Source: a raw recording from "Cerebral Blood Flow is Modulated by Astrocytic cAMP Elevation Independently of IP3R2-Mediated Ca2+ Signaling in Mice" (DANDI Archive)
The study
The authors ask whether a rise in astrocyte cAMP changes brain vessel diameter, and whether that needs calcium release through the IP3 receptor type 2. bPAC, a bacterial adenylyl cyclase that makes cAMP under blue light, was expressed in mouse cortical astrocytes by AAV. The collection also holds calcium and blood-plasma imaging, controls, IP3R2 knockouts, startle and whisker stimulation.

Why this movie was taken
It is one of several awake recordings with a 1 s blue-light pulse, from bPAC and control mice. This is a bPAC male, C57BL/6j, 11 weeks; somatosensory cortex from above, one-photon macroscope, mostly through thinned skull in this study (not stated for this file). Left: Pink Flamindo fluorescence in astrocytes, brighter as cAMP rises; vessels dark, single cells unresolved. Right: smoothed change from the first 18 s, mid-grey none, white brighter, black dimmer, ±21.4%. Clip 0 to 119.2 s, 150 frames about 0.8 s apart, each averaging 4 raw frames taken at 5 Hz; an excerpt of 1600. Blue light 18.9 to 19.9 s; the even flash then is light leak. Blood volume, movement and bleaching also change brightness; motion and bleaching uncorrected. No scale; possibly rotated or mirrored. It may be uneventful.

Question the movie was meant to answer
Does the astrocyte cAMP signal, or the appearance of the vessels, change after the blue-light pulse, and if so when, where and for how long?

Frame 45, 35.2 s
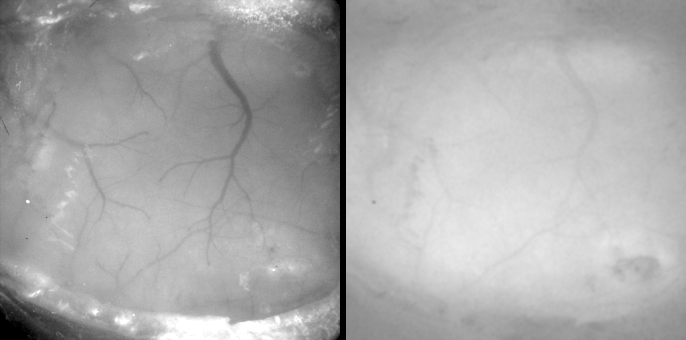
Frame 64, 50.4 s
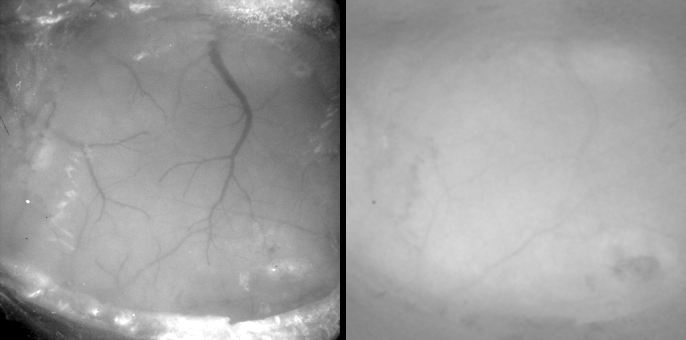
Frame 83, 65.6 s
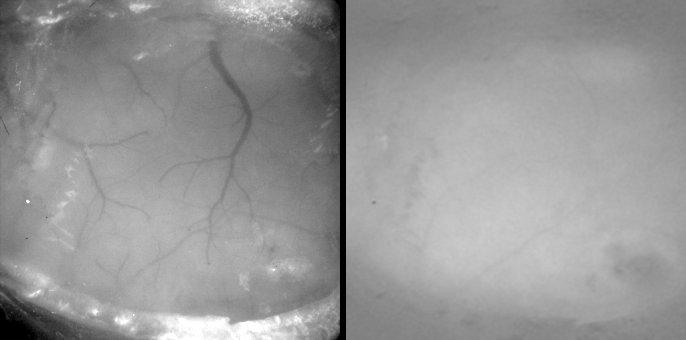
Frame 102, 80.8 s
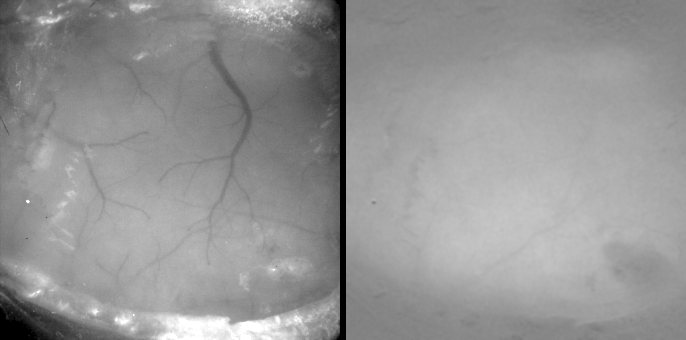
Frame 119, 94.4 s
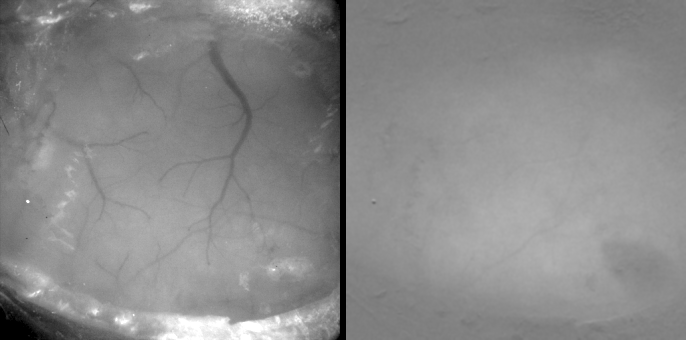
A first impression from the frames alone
Two groups of vessels respond differently: a lasting darkening in the oblique vessel and thin branch, a transient one in the trunk and left tree. Seen: trunk and left tree are dark in the change map at 24.8-27.2 s and 33.6 s, then fade into the tissue by about 40.8-47.2 s. The oblique vessel and the thin branch at the left stay dark through 36.8-68 s, and the oblique vessel returns at 77.6, 94.4 and 109.6 s. The oblique vessel also seems to continue past the lower trunk branches instead of starting from them, so it may be a separate crossing vessel. Known: haemoglobin absorbs this light, and in a ratio map purely multiplicative absorption cancels, so sensor gain alone should not leave a dark vessel unless static background light is present. Inference: these may be veins that hold extra or less oxygenated blood after arteries have recovered, which would be a delayed venous phase after the astrocyte cAMP rise.

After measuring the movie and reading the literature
Two crossing brain vessels stay darkened longer
After a flash of light raised the messenger cAMP in one mouse's astrocytes, two faint surface vessels that cross the large dark ones stayed darkened for over a minute while the large ones faded back sooner, but this one-colour movie cannot tell whether they widened or were merely revealed by the brighter tissue.

What cannot be tested comes first. No plasma dye, second wavelength or background frame exists here, so vessel type and dilation are untested, and the one width test available found no widening of the faint vessels.

What is seen is real for the named vessels. Traced on the baseline image alone, the oblique vessel deepens by 0.53 of its contrast early and 0.30 at frames 85-120, and the thin left branch by 0.33 and 0.19. Seven dark-tree paths give 0.06-0.20 early and -0.03 to 0.07 late. Drift is at most 0.22 px. The oblique vessel is a separate one that crosses the trunk's branches. Its later 'returns' are shared swings on a slow decay.

The group is narrower than the first reader's title suggests. Of nine faint vessels, four respond strongly and five behave like the dark trees. The pattern repeats in the same mouse. In a second bPAC mouse two of two faint vessels last longer, but not with larger amplitude; in a third mouse it fails on a fairly traced path. Neither of two controls shows it, though controls also lack the tissue brightening.

The proposed delayed venous phase is not supported: both vessels are already darkened at 20.8-23.2 s, before the trunk recovers. They are faint and cross the dark trees, which suggests arteries, but no consistent taper was found, and one twig of the dark trunk tree behaves as they do.

Two causes remain close. Haemoglobin contrast can deepen simply because the sensor brightens over static light. A shared static background is rejected: trunk and oblique vessel, side by side, would need sensor fractions of 0.53 and 0.20, and the repeat agrees. So either the crossing vessels hold more blood while cAMP is high (about 45%), or they carry more static light that brightening tissue reveals (about 43%). Against dilation stand the unchanged width, a decay that follows tissue brightness, steady contrast of the evoked light, and an onset lag clear in only one vessel of one recording. Averaging four frames could hide a small width change but not create the difference.

The source paper's title already states that astrocyte cAMP modulates blood flow; its text was not available. The nearest opened works are on blood occlusion of fluorescence and artery-vein differences in awake cortex. This is a repeatable observation in one mouse, probably a mixture of a known vascular effect and a known optical confound.

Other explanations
1. Vessel-specific static light plus sensor gain, about 43%. For: contrast of the evoked light is steady in the oblique vessel (-0.060 early, -0.065 late) and thin branch (-0.056, -0.058), and in the repeat (-0.036, -0.038; -0.044, -0.044); decay matches tissue gain (0.58 against 0.58); no reproducible lag; no widening; faint baseline contrast correlates with larger d/c (Spearman of |c| with early d/c -0.54), as filling of the dip would give. Against: needs very different static light in neighbouring vessels, and the main-movie oblique lag.
2. Reader's delayed venous phase, about 7%. The vessels are already dark at 20.8-23.2 s (0.24 and 0.27) and do not start after the trunk recovers. Vessel type was not measured, so a vein is not strictly excluded.
3. One uniform static background, about 2%: fits the trunk and left tree (fraction about 0.5), rejected for both classes together.
4. Motion, focus, or blue light without bPAC, about 3%: drift at most 0.22 px, corrected; 0 of 2 controls.
Part of the duration difference is ordinary drift: trunk and left tree carry a fitted lightening of 0.04 of c per 100 s, and control vessels lighten by up to 0.06 of c.

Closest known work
Nearest by optics, PMC12119086 (passages opened): blood absorption contaminates widefield and two-photon GFP signals, and arteriole diameter changes occlude cells; no astrocyte cAMP.
Nearest by biology, PMC10487464 (passages opened): optogenetic astrocyte Gq/calcium in the same cortex, artery measured, transient activation did not dilate it; this study drives cAMP instead.
PMC11931294 (passages opened): different artery and vein responses in awake thinned-skull imaging, triggered by locomotion, multi-wavelength.
PMC5544736 (passages opened): Pink Flamindo, 567/590 nm; no vessel result in the passages read.
PMC9780254 (opening only, not opened): astrocyte calcium and sustained arteriole dilation.
Left as possibly new: only the differing vessel time courses in the Pink Flamindo channel of this mouse.

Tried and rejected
- Pixelwise ridge analysis: swamped by bright skull spots and focal patches.
- Gaussian width: too imprecise on the faint vessels; a small trunk widening in the main movie (+0.25 px, CI 0.18-0.30) did not repeat (+0.02).
- Decay alone cannot separate dilation from gain.
- 'All faint vessels last longer': rejected, 5 of 9 faint paths behave like the dark trees.
- Mouse 223 as a repeat: rejected, seen only when traced on its own change map.
- Taper as artery evidence: inconclusive.
- Upper oblique segment not relied on: c only -0.001 to -0.003.
- Processing: the 4-frame average and 340-px resize blur width changes of a 4-px vessel but cannot create a difference between neighbouring vessels that recurs in two recordings; clipping is negligible (1.5e-5 of pixels) and no frames repeat. The right panel's percentage change does make static-light effects look like vessel events; I worked from the left panel with gamma undone. The excerpt ends at 119 s, so full recovery is not seen.

